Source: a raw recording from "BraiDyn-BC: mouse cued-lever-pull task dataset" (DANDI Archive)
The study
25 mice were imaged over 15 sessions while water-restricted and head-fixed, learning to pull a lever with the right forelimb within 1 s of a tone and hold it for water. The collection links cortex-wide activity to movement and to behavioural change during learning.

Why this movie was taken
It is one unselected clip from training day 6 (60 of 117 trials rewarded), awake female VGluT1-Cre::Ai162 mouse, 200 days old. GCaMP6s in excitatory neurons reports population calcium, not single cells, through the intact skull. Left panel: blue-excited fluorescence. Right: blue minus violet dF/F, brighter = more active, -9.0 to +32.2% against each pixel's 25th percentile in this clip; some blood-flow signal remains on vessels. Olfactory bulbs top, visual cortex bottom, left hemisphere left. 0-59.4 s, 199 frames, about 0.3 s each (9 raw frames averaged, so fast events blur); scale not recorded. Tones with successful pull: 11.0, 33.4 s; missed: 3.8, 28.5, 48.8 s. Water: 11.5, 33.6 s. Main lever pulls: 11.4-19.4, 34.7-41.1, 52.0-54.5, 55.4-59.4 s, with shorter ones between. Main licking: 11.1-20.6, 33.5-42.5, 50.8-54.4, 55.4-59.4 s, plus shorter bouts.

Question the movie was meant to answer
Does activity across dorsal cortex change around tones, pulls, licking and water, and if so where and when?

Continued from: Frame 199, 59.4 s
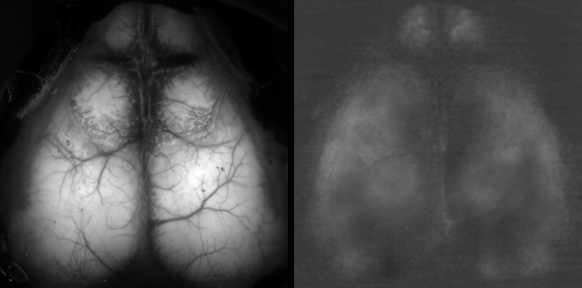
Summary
Excitatory neurons of dorsal cortex moved between a few recurring, mostly bilateral regional patterns, reported as pooled calcium through GCaMP6s. During rewarded holding and licking, probable hindlimb and trunk cortex became active, with anterolateral, probably forelimb and orofacial, territories (14.4–18.0 s; from 34.2 s). The same territories rose during uncued pulls and licking (52.2–53.4 s, and weaker to 59.4 s) and once with only a single lick (47.1 s), fitting body movement and its sensory feedback. As licking ended, activity moved to lateral sensory and visual cortex (21.3–22.8, 43.5–44.7 s), with probable whisker motor foci; a faster lateral and frontal switch came at 54.3–54.6 s. Brief, widespread surges came at 2.1, 8.4, 10.2, 23.1, 30.9, 33.3, 45.0 and 54.6 s. They appear at full size in uncorrected fluorescence, vary in pattern, come without visible displacement of the brain and decay within the range of GCaMP6s, so they are probably mostly neuronal. Six of the eight began at a lick onset or up to about 0.4 s before it. Cortex-wide signal varied about twice as much in the gaps between long bouts, where sensorimotor troughs also fell (3.9, 29.4, 32.1, 50.7 s), as during the bouts, fitting quiet wakefulness in other mice (PMC6331430). The midline sinus brightens near most lick onsets and is probably vascular.

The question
The movie answers partly. Activity clearly changes around movement: limb, trunk and anterolateral cortex rise during pulling and licking (18.0, 34.8, 52.2, 59.4 s), frontal and lateral cortex often surge as a short lick bout starts (2.1, 23.1, 45.0 s), and lateral and visual cortex take over after licking (22.8, 43.5 s). No tone response is resolved: the 33.3 s surge abuts the tone but also the first lick and pull, no surge follows the other four tones, and sensorimotor troughs surround two missed tones (3.8, 28.5 s) and both rewarded ones (11.0, 33.4 s). Water arrives within about 0.5 s of tone, pull and licking, so its effect cannot be separated; similar limb activation without water at 52.2 s argues against reward being necessary. Left forelimb dominance, expected for the right paw, appears around short pulls at 20.1, 24.0–24.6 and 41.7 s but not in the long holds, and reverses at 45.0 s. Two rewarded trials in one session cannot address learning.

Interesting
First, widespread surges often meet or slightly precede the start of licking, two with a shared right bias in probable barrel and whisker motor cortex (30.9, 45.0 s). They may be the arousal or whisking that launches a lick. They are not tied to the task: in a resting recording of this mouse on a later day, similar surges also occurred without tones, licks or pulls. Some GCaMP6 lines show interictal-like events of comparable size (PMC5604087), but the varied patterns and lick timing here argue against that. I am moderately confident in the lick link, less in its cause. Whisker and face video, whisker trimming, faster imaging and a field-potential recording would test it.

Second, limb and trunk patches weaken while the lever is still pulled (37.2–41.1 s) and become ring-like at 57.6–58.2 s. They may track movement or postural change more than steady holding, with neighbouring body maps receiving different input. I have low to moderate confidence; paw and load sensors plus somatotopic mapping would help.

Third, the olfactory bulbs fluctuate partly independently of cortex, bright at 43.5 s, low at 44.7–45.0 s and bright again at 59.4 s. Sniffing or odour input could drive this, though haemodynamics could contribute. I am confident they fluctuate, not why. Recording respiration, with controlled odours and a calcium-insensitive fluorophore control, would separate these.

